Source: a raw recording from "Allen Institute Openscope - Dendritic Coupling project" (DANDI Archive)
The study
Awake, head-fixed mice, free to run on a wheel, watch Gabor-patch sequences or natural movies they were habituated to, whose patterns are violated in later sessions. The project asks whether coupling between apical dendrites and cell bodies of pyramidal neurons depends on how well visual input matches predictions.

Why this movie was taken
It is one of many recordings, not chosen for what it shows. Female mouse 621603 (Rbp4-Cre;Camk2a-tTA;Ai93, 171 days) expresses GCaMP6f in layer 5 pyramidal neurons; brightening reports calcium rises. Two-photon imaging in visual area PM, two planes at once: left, nominal 20 µm, aimed at apical dendrites; right, nominal 267 µm, aimed at cell bodies. Bright cells can ghost at the same spot in the other panel. The clip runs 0 to 44.41 s, 160 frames about 0.28 s apart, each averaging 3 raw frames (10.7 Hz). Data were motion-corrected and denoised. Contrast is fixed but separate per panel: left spans only 432 to 467.3 raw units, right 450 to 909, so brightness cannot be compared between panels. Movies: 'Touch of Evil' forward then reversed 0.7-9.7 s; 'worms' forward then reversed 10.7-19.8 s; 'flower' reversed then forward 20.8-29.8 s; 'worms' reversed 30.8-39.8 s; 'Touch of Evil' reversed from 40.8 s; 1 s blanks between. Recorded mean running speed is 0 throughout. Scale not recorded; orientation may be rotated or mirrored.

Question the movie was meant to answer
Does calcium signal change in either plane during forward and reversed movies, where and when, and how do the two planes relate?

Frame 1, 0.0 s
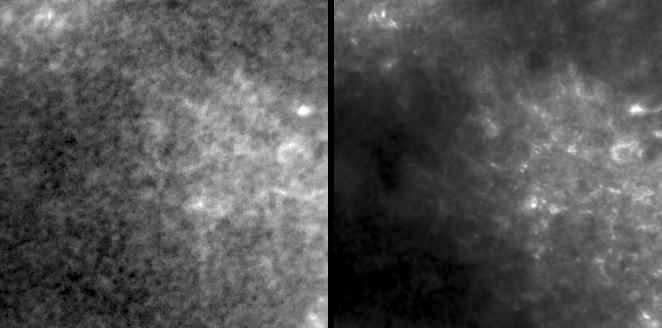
Layer 5 pyramidal neurons in visual area PM carry the GCaMP6f here. Each cell body fires on basal input near it, while its apical dendrite climbs to a tuft in layer 1, where feedback from higher areas arrives. In other work, strong tuft input can trigger dendritic calcium spikes, and somatic spikes can travel back up the trunk, so activity in the two compartments can rise together or apart. GCaMP6f reports such calcium rises over tenths of a second. The recording asks whether familiar movies played forward or reversed shift that relationship.

At 0.0 s the screen is still blank, so this is a baseline in a stationary mouse. In the deeper plane, labelled neuropil fills one side of the field as fine, beaded processes, with a compact bright body trailing a process and a ring-like cluster beside it. The opposite side is dim, probably because of sparse expression or an overlying vessel. The superficial plane shows mostly diffuse signal, and its brightest spots match the deeper ones in position, so these are probably ghosts rather than tuft activity. One frame cannot separate resting fluorescence from ongoing firing; changes over time will have to do that.

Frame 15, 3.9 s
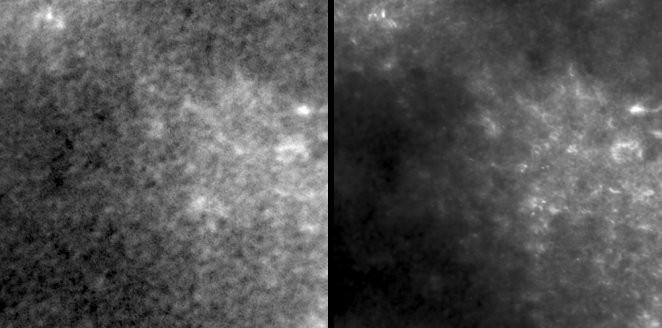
At least four layer 5 structures take up calcium almost together at 0.6 to 0.8 s, around the blank-to-movie switch at 0.7 s, while the diffuse neuropil shows no matching burst. In the deeper plane, a spot on the rim of the ring-like cluster flares first, at 0.6 s, and is mostly gone by 1.1 s. By 0.8 s a thin process at the upper edge of the neuropil, a short process low in the neuropil and a spot at the field's edge are all bright. The low process saturates only until 1.1 s, whereas the upper process is brightest at 0.8 s, stays bright to about 1.7 s and has largely faded by 2.5 s, so the bursts probably differed in length. Spots in the central cluster follow, peaking at 1.7 s. The rim spot begins within the frame that contains movie onset, so a visual onset response, shared spontaneous input and chance are all possible.

In the superficial plane, the patch matching the ring brightens modestly and slowly after the rim flare, while the deep ring's upper rim rises only slightly at about 2.0 to 2.8 s. A ghost blurred in time could do this, and the narrow contrast range leaves tuft activity unproven. The compact bright body barely changes, but its core is clipped at the display maximum, so this could be high resting fluorescence or hidden activity.

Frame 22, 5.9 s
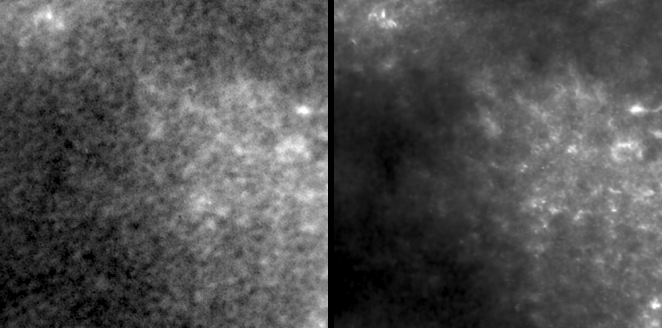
Most labelled layer 5 processes stay near baseline as the forward movie gives way to its reversal, which I place at about 5.2 s, assuming equal halves. In the deeper plane, one compact spot near the field's lower corner, on the neuropil side, is inconspicuous through 5.6 s and clearly bright at 5.9 s. So abrupt a rise probably reflects calcium entry during a short burst in one dendrite or bouton. It follows the presumed reversal by roughly half a second, so a visual response is possible, but a single event cannot be separated from spontaneous firing.

Spots within the central cluster vary modestly, without a shared rise across the neuropil that would indicate a population response to the switch. In the superficial plane, the patch over the ring stays bright, but the new deep flare has no clear counterpart. That gives no evidence of tuft coupling, though a weak match could be lost in noise.

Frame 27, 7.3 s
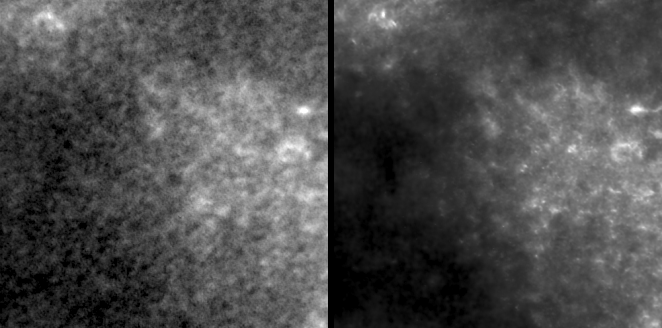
Single layer 5 processes keep firing briefly and at different times during the presumed reversed half, without recruiting the surrounding neuropil. In the deeper plane, the flare near the lower corner is already weaker at 6.1 s and close to baseline by 6.4 s. Meanwhile, a small spot in the dim margin beside the neuropil appears faintly at 6.1 s, peaks at 6.4 s and has largely faded by 6.7 to 7.0 s. A spot at the lower edge of the central cluster also peaks at 6.4 s. The fast decays suit GCaMP6f after one or a few spikes, as calcium is buffered and pumped out. The two peaks could belong to one neuron's branches or to separate cells; brief tissue movement is less likely because neighbouring processes stay steady.

The superficial plane shows no clear counterpart to these flares. Its patch over the ring now looks more ring-like itself, which strengthens the ghost explanation over tuft activity.

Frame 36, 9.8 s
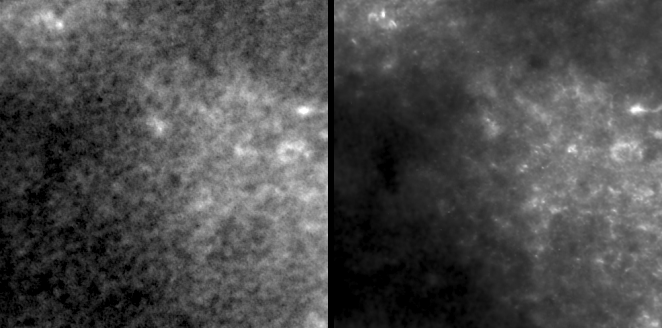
Two spots in the deeper plane fire briefly as the presumed reversed half ends, and a superficial patch brightens more slowly. In the deeper plane, the brightest spot of the central cluster flares at 7.8 s and is much weaker by 8.1 s. A spot on the neuropil's edge is already bright at 7.8 s, peaks near 8.1 s and has largely faded by 8.9 s. Its longer signal could reflect a longer burst. Their overlap could mean shared input, but one coincidence is weak evidence.

In the superficial plane, a patch beside the site of that edge flare strengthens from about 8.4 s through 9.8 s, while the matching deep patch changes only slightly and the stronger edge flare leaves no clear superficial copy. Taken alone, that would suggest tuft calcium. A ghost remains likelier, because the superficial image is almost a copy of the deep one at about 8% of its strength, and denoising of so weak a signal draws on neighbouring frames. The same blurring means the patch's start cannot be timed closely enough to say whether it precedes the 9.7 s blank.

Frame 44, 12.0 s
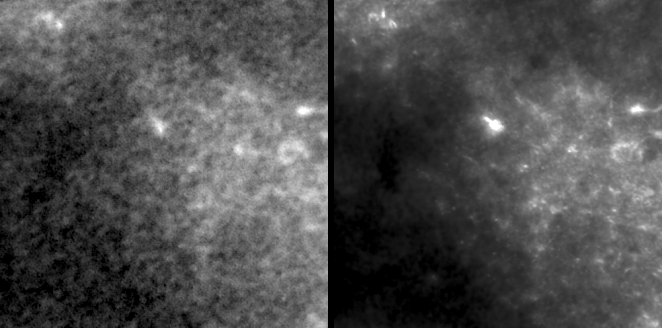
A single layer 5 neuron fires strongly about three quarters of a second to a second after the 'worms' movie starts at 10.7 s. In the deeper plane, a faint patch at the neuropil's inner edge is still near baseline at 11.2 s, is clearly bright by 11.5 s, then saturates by 11.7 s as a compact body with a short stub, and has begun shrinking by 12.0 s. The shape suggests a cell body with its first dendrite or a thick trunk, and the size of the rise suggests a burst of spikes. The neuropil stays steady, so this is one cell, and a single event cannot show that the movie drove it.

The superficial patch at this same position has been bright for more than two seconds and now takes on a similar elongated form, peaking with the deep burst but without a matching jump. A shape shared with the deep cell, together with a rise too smooth and too early for GCaMP6f, is what a ghost spread over time by denoising would produce. Real tuft calcium preceding the burst is not excluded, but nothing here requires it.

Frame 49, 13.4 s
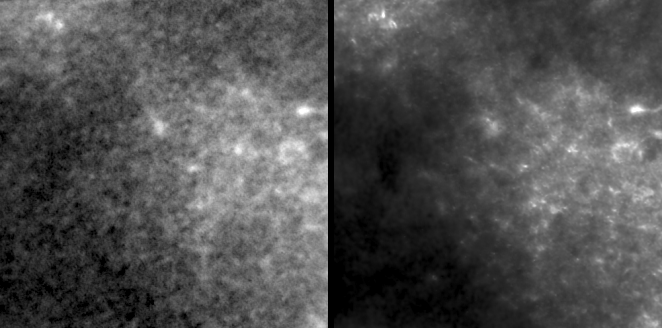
The neuron that burst after 'worms' began is now recovering, with no sign that it fires strongly again while the forward movie continues. In the deeper plane, its saturated body dims sharply by 12.3 s, then fades more slowly to a soft glow around a thin process by 13.4 s. That course fits GCaMP6f after a burst ends, as calcium is pumped out and buffered, though saturation hides the true peak and early decay rate. The response was therefore transient; a brief onset response or a chance burst could both produce it.

A separate small process in the dim margin flares at 12.6 s and is almost gone by 12.8 s, probably a very brief firing event, while the surrounding neuropil stays steady.

The superficial patch over the bursting cell loses its elongated form only gradually and remains visible. This mismatch could mean slower tuft calcium, but a ghost smoothed over time by denoising is still the simpler reading.

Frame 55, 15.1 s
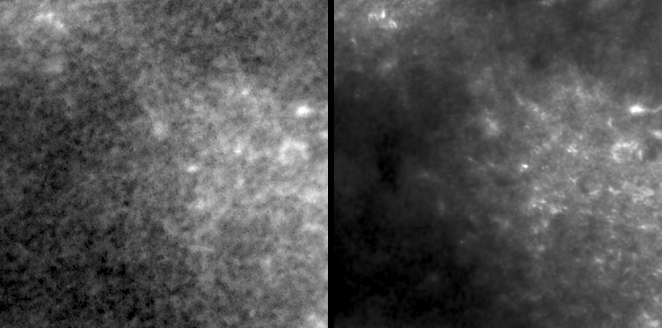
Two layer 5 processes fire briefly late in the presumed forward half of 'worms', while the neuron that burst earlier settles. In the deeper plane, a small spot on the neuropil's inner edge is unremarkable at 13.7 s, saturates at 14.0 s, looks largest at 14.2 s and shrinks back almost to its earlier size by 15.1 s. A thin process in line with it brightens slightly at 14.0 to 14.2 s, so the two may be parts of one neuron's dendrite or axon. A second short process, near the compact bright body, flares at 14.2 to 14.5 s and is nearly gone by 14.8 s. Their near-overlap could reflect shared input, but the neuropil stays steady. Both precede the presumed reversal near 15.2 s.

The matching superficial spot is already visible at 13.4 s, before the deep flare, peaks with it at 14.2 s and then lingers. Over the earlier bursting cell, the superficial patch holds until about 14.5 s and fades by 15.1 s, roughly 2.8 s after the deep burst waned, while the faint deep glow barely changes. Both time courses suit ghosts smeared over a few seconds by denoising, and neither says how much of the deep glow is resting fluorescence.

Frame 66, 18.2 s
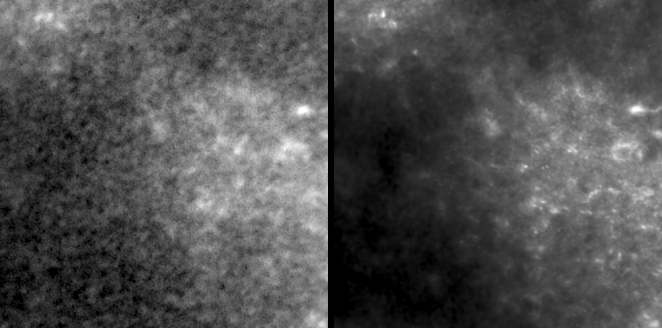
Single layer 5 processes fire one after another in the presumed reversed half of 'worms', with no shared rise in the neuropil after the switch near 15.2 s. In the deeper plane, a thin curved process beside the central cluster lights up first, at 16.2 to 16.5 s, then dims. A small spot near the field's edge, below the ring-like cluster, flares at 17.0 s and is weaker by 17.6 s. A brighter compact spot lower in the neuropil saturates at 17.3 to 17.6 s and is nearly gone by 18.2 s. The curved process brightens again at 17.9 s and is already weaker by 18.2 s. These look like brief bursts in separate dendrites or axons. They are spread from about 1 to 2.7 s after the presumed reversal, so later movie content or spontaneous firing is likelier than one response to the switch.

The inner-edge spot dims in the deeper plane by about 16.2 s, while its superficial match lingers until 17.0 s and is faint by 17.6 s. That lag, about 2.8 s after the deep spot's brightest moment, suits a ghost smoothed over time, though slower tuft calcium is possible. The superficial ring patch becomes less ring-like while the deep ring keeps its shape, a mismatch that noise could explain.

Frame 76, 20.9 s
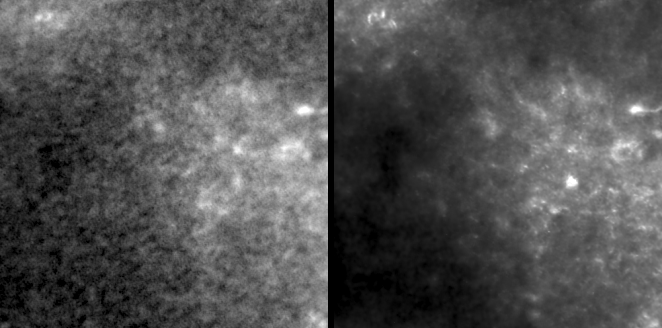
Three layer 5 processes fire close together during the blank between movies, and one keeps accumulating calcium. In the deeper plane, a spot in mid-neuropil is already creeping up by 19.8 s, as 'worms' ends, and one in the central cluster joins it by 20.1 s. By 20.4 s both are bright, along with a third, abrupt one near the neuropil's upper edge. By 20.9 s the cluster and upper spots have largely faded, while the mid-neuropil one has swollen to saturation, probably because spiking continued in a thick dendrite or small body.

All three rises precede 'flower' at 20.8 s, so 'flower' did not start them. An offset response is possible for the two later ones, but less so for the mid-neuropil spot, which was starting before the blank could have acted. Shared spontaneous input, one neuron's branches and chance overlap also fit; the diffuse neuropil stays steady. Earlier, a spot in the dim margin flares alone at 19.0 s and fades by 19.6 s.

The superficial plane shows at most a faint, compact match to the mid-neuropil burst, which a ghost could explain, so tuft coupling remains unproven.

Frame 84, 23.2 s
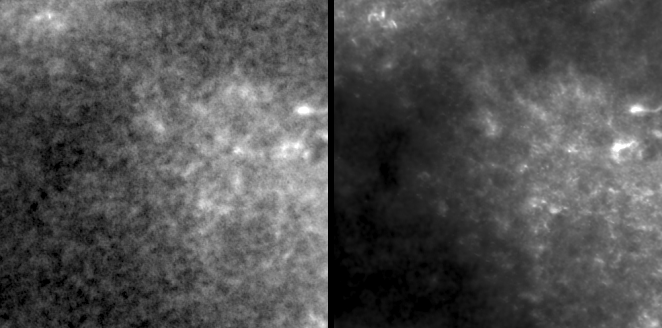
One layer 5 neuron finishes its burst early in reversed 'flower', and calcium then rises in a different structure about two seconds into the movie. In the deeper plane, the mid-neuropil burst is still saturated at 21.2 s but only a small spot by 21.8 s. This fast clearance suits GCaMP6f once spiking stops. The inner-edge patch brightens weakly around 22.3 s and settles by 22.9 s. The ring-like cluster then brightens on one side at 22.9 s and saturates there by 23.2 s, with the signal reaching along its upper rim. A burst in a dendrite or cell bordering the ring probably explains this one-sided rise, though uneven filling of a single cell is possible. The neuropil shows no shared rise, so this is local activity, and movie content or spontaneous firing could drive it.

The superficial ring patch sharpens at most slightly as the deep rim saturates. A weak ghost would suffice to explain that, so tuft calcium remains unproven.

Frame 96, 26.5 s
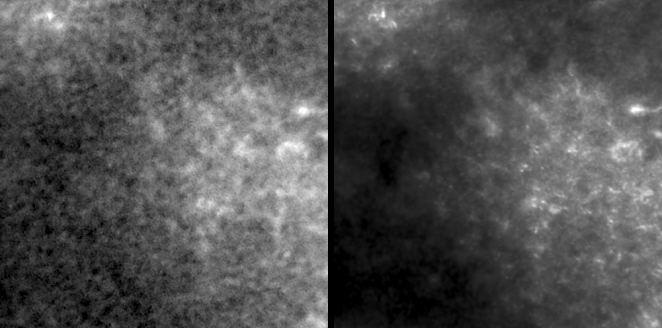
The ring-bordering structure finishes its burst before the presumed switch to forward 'flower' near 25.3 s, and one brief deep event falls close to that switch. In the deeper plane, the saturated rim dims by 23.7 s and matches the rest of the ring by 24.3 s, so this was a single transient. A compact spot low in the neuropil is bright at 25.4 to 25.7 s and has faded by 26.0 s, probably a few spikes in one dendrite or bouton. It comes too soon after the switch for a visual response to be likely, and the neuropil shows no shared rise.

In the superficial plane, a thin process below the ring stands out more clearly from 24.9 s through 26.5 s, without an obvious simultaneous deep match. It is a weak candidate for tuft activity, because the superficial image otherwise copies the deep one and denoising can shift a faint ghost by two to three seconds. Tissue movement is unlikely, since the deep processes hold their positions. A process at the neuropil's upper edge becomes clearer in both planes, as a ghost would.

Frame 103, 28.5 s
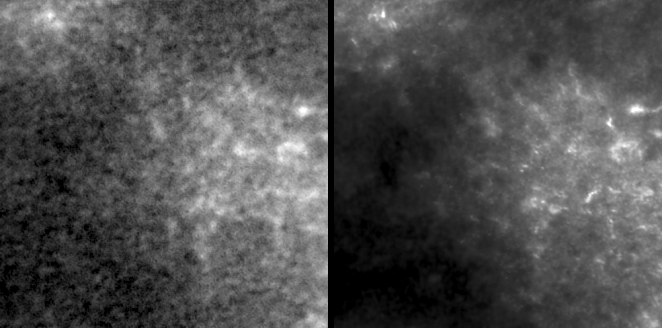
Layer 5 processes fire in quick succession during the presumed forward half of 'flower', still without recruiting the diffuse neuropil. In the deeper plane, a spot on a thin process below the ring brightens at 27.1 s, saturates at 27.4 s as a small swelling with a tail, and is almost back to its earlier level by 27.9 s, probably after a short burst in one dendrite or bouton. Three more follow within half a second: a spot at the field's edge and one in the upper central neuropil at 27.7 s, then another in the central cluster at 27.9 s, and they have largely faded by 28.2 s. By 28.5 s a short process between the ring and the bright body has lit up, as has a curved one below the ring that was already rising at 28.2 s. These last two could share input or be branches of one neuron.

The superficial thin process noted at 26.5 s has a deep match, the process that fired at 27.4 s. The superficial copy is brightest at that same moment and is weakening by 28.5 s, so its early, plateau-like rise is best explained as a ghost spread over two to three seconds by denoising. Tuft calcium preceding the burst would be an unlikely coincidence of place.

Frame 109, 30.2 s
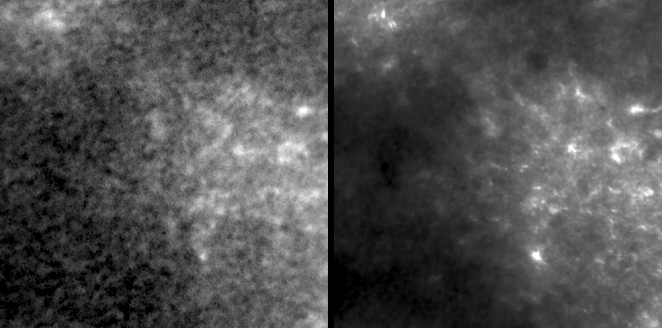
Several layer 5 structures take up calcium together just after 'flower' ends at 29.8 s, resembling the grouping in the blank at 20.4 s. In the deeper plane, a point on the neuropil's inner edge and an edge-of-field process below the ring light up at 29.9 s. By 30.2 s the inner-edge point has saturated as a compact body, probably a bursting soma or thick dendrite, and the ring's lower rim, a central spot and an upper-edge process have also brightened. The central spot was strengthening from about 29.3 s, so movie offset cannot explain every rise; shared spontaneous input and chance overlap are possible, and the diffuse neuropil shows no comparable rise.

Earlier, the curved process fades by 28.8 s just as the one between ring and bright body peaks, making branches of one neuron less likely. A separate spot beyond the dim margin flares alone at 29.0 s.

The superficial plane shows a small match to the inner-edge burst that is already present at 28.5 s, well over a second ahead of the deep rise. A lead that long at exactly the same spot fits a time-smoothed ghost better than tuft calcium, which would have to precede the burst.

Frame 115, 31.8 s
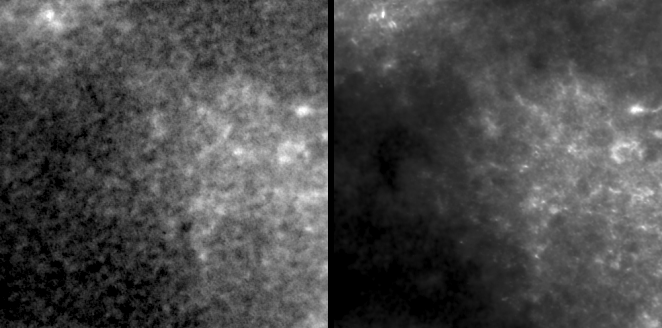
The grouped burst winds down and one more layer 5 structure fires around the start of reversed 'worms' at 30.8 s. In the deeper plane, the inner-edge body is largest at 30.4 s, shrinks to a point by 31.0 s and is nearly back to a thin process by 31.8 s. The central spot dims first, by 30.4 s, whereas the ring's lower rim and the upper-edge process stay bright until about then and fade by 31.0 s. These staggered decays suggest bursts of different lengths, so any shared input did not impose one common firing pattern.

Below the ring, a branched structure is already bright at 30.7 s, saturates at 31.0 s and blends back by 31.6 s, probably a dendrite or cell firing a short burst. It rises too early for the new movie to be a likely trigger. No shared neuropil rise follows onset.

The superficial match to the inner-edge burst softens gradually, and the branched burst has no clear counterpart, so tuft coupling remains unproven.

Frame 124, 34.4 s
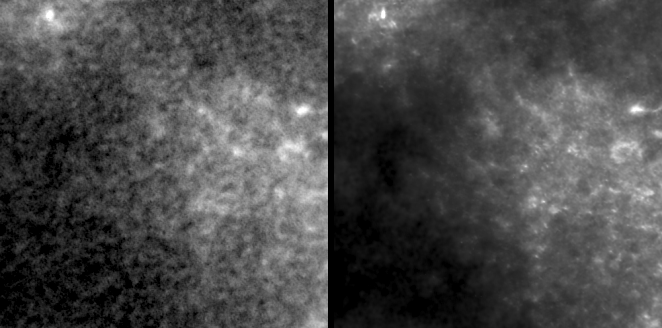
Four separate layer 5 structures take up calcium in a loose sequence about 2.2 to 3 s into reversed 'worms', after a quiet stretch. In the deeper plane, a spot in the central cluster and one at the field's edge are already rising at 33.0 s. The cluster in the far corner, across the dim zone from the neuropil, brightens by 33.2 s and saturates by 33.5 s. The central spot and the tip of a process at the neuropil's upper edge peak slightly later, at 33.8 s. All four have mostly fallen back by 34.1 to 34.4 s, so the bursts were probably short. Their wide spacing makes shared input plausible, but their staggered starts leave chance overlap possible, and the neuropil shows no shared rise. This grouping falls within a movie, so the idea that such groupings belong to blanks weakens.

The superficial plane shows no jump with the corner burst; its corner patch is already stronger by 31.8 s, changes smoothly and stays bright at 34.4 s. Its inner-edge patch lingers until about 33.0 s and is almost gone by 34.1 s, well after the deep burst there ended. One patch leads and the other lags by up to nearly three seconds, as time-smoothed ghosts would; slow tuft calcium could explain only the lag.

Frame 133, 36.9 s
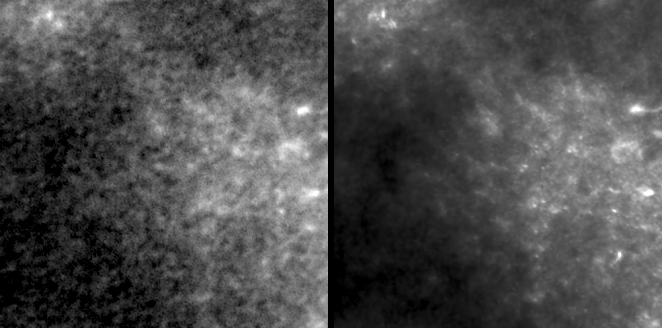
Layer 5 processes stay mostly quiet through the middle of 'worms', listed as reversed throughout, and then two fire near 36.9 s. In the deeper plane, the structure below the ring, near the site of the 31.0 s burst, is slightly stronger by 36.0 to 36.3 s and saturates by 36.9 s as a compact body. A short process lower in the neuropil is inconspicuous at 36.3 s and bright by 36.9 s. The gradual and abrupt rises suggest accumulating spikes in one and a short burst in the other, probably in separate dendrites or cells. The diffuse neuropil shows no shared rise.

In the superficial plane, the match to the first structure sharpens by about 36.0 s, ahead of the deep saturation, while the lower process has no clear match. The corner spot there stays bright until about 36.3 s and dims by 36.9 s, long after the deep corner burst. This lead and lag both suit time-smoothed ghosts, though tuft calcium with its own timing remains possible.

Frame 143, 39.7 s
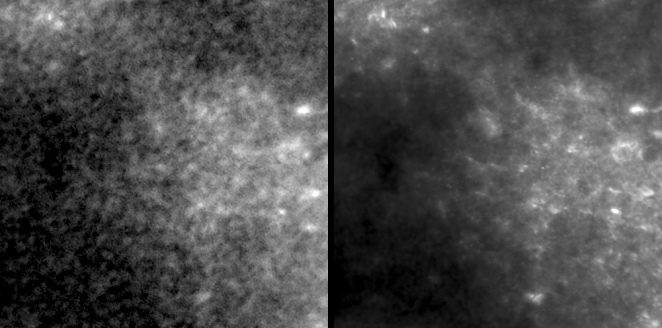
The neuron or dendrite below the ring completes a longer burst in late reversed 'worms', while other layer 5 structures fire in sequence rather than together. In the deeper plane, its saturated body keeps growing to 37.4 to 37.7 s, shrinks by 38.3 s and is near baseline at 39.7 s, so spiking probably continued after 36.9 s. The lower process has largely faded by 37.7 s, fitting a shorter burst in a separate structure. A patch at the neuropil's lower edge then brightens gradually, peaks near 38.8 s and remains raised, while a paired spot in the dim margin flares at 38.8 s and is almost gone by 39.1 s. A compact spot below the ring brightens by 39.1 s, before the 39.8 s blank, so movie offset did not start it. The diffuse neuropil shows no shared rise.

The superficial match to the lower-edge patch is visible by 37.7 s, ahead of the deep peak, and the match to the large burst outlasts it. Time-smoothed ghosts explain both, so independent tuft calcium remains unproven.

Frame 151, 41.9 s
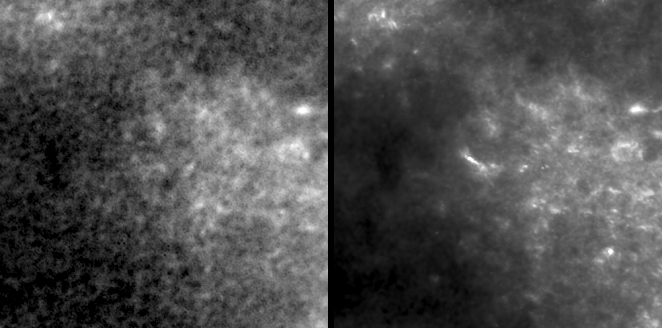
A layer 5 process takes up calcium strongly about a second after reversed 'Touch of Evil' begins at 40.8 s, following smaller bursts in and around the blank. In the deeper plane, the spot below the ring and the lower-edge patch both fade by 40.5 s as their calcium clears. Small spots in the central cluster and near the far corner then flare, at about 40.5 and 40.8 s. A spot in the dim margin is already bright at 40.8 s and gone by 41.6 s, too early for the movie to be a likely trigger.

At the neuropil's inner edge, one tip brightens slightly at 41.6 s, and by 41.9 s an elongated process saturates within a softer glow, probably a dendrite with out-of-focus parts of the same cell. A compact spot low in the neuropil fires alongside it. Onset drive or shared input is possible, but the diffuse neuropil stays steady.

The superficial plane shows no clear match to the new process. Its spots below the ring fade after their deep counterparts, again as time-smoothed ghosts would.

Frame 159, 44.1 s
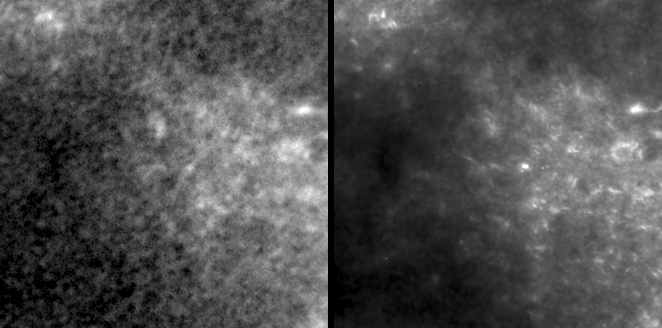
Two deep bursts end together early in reversed 'Touch of Evil', and a new one begins about 3.3 s into the movie. In the deeper plane, the inner-edge process and its surrounding glow are strongest at 42.2 s, then collapse to a thin, dim process by 42.7 s. The low compact spot fades over the same interval, so spiking probably stopped in both at about the same time. Shared input could explain this, or they could be parts of one neuron. A spot at the neuropil's upper edge flares only at 42.7 s, and a faint one in the dim margin only at 43.9 s. A small inner-edge spot then strengthens slightly at 43.9 s and saturates by 44.1 s, probably a burst in one dendrite or bouton. The diffuse neuropil stays steady.

In the superficial plane, a patch near the inner edge becomes clearer by 43.9 to 44.1 s while its deep match barely changes. It could be tuft calcium, but earlier time-smoothed ghosts also led deep bursts, and the clip ends too soon to tell.

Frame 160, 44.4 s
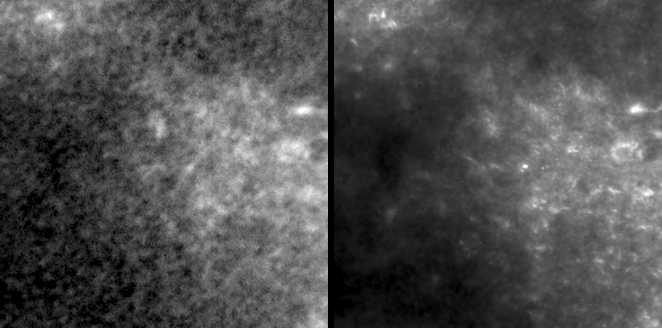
The inner-edge burst is already ending as the clip closes: in the deeper plane its saturated spot shrinks within one frame, and the faint dim-margin spot is almost gone, so both probably reflect only a few spikes. A spot on a process below the ring is brighter at 44.4 s, and a soft, blurred patch within the dim zone strengthens slightly, perhaps an out-of-focus cell or dendrite beginning to take up calcium. With no later frame, neither rise can be confirmed.

In the superficial plane, the inner-edge patch is essentially unchanged from 44.1 s. Earlier superficial patches brightened up to 2.8 s before the deep burst at the same place, so this one could be the ghost of a burst falling after the clip; it cannot be claimed as tuft calcium.

Across the clip, deep calcium rises were brief, local and scattered through movies and blanks, with no consistent forward, reversed or switch response. The superficial image was almost a copy of the deep one, at about 8% of its strength, and its changes spread some 2.8 s to either side of deep bursts. It held no tuft signal that could be separated from the ghost, so this recording shows neither tuft–soma coupling nor its absence.

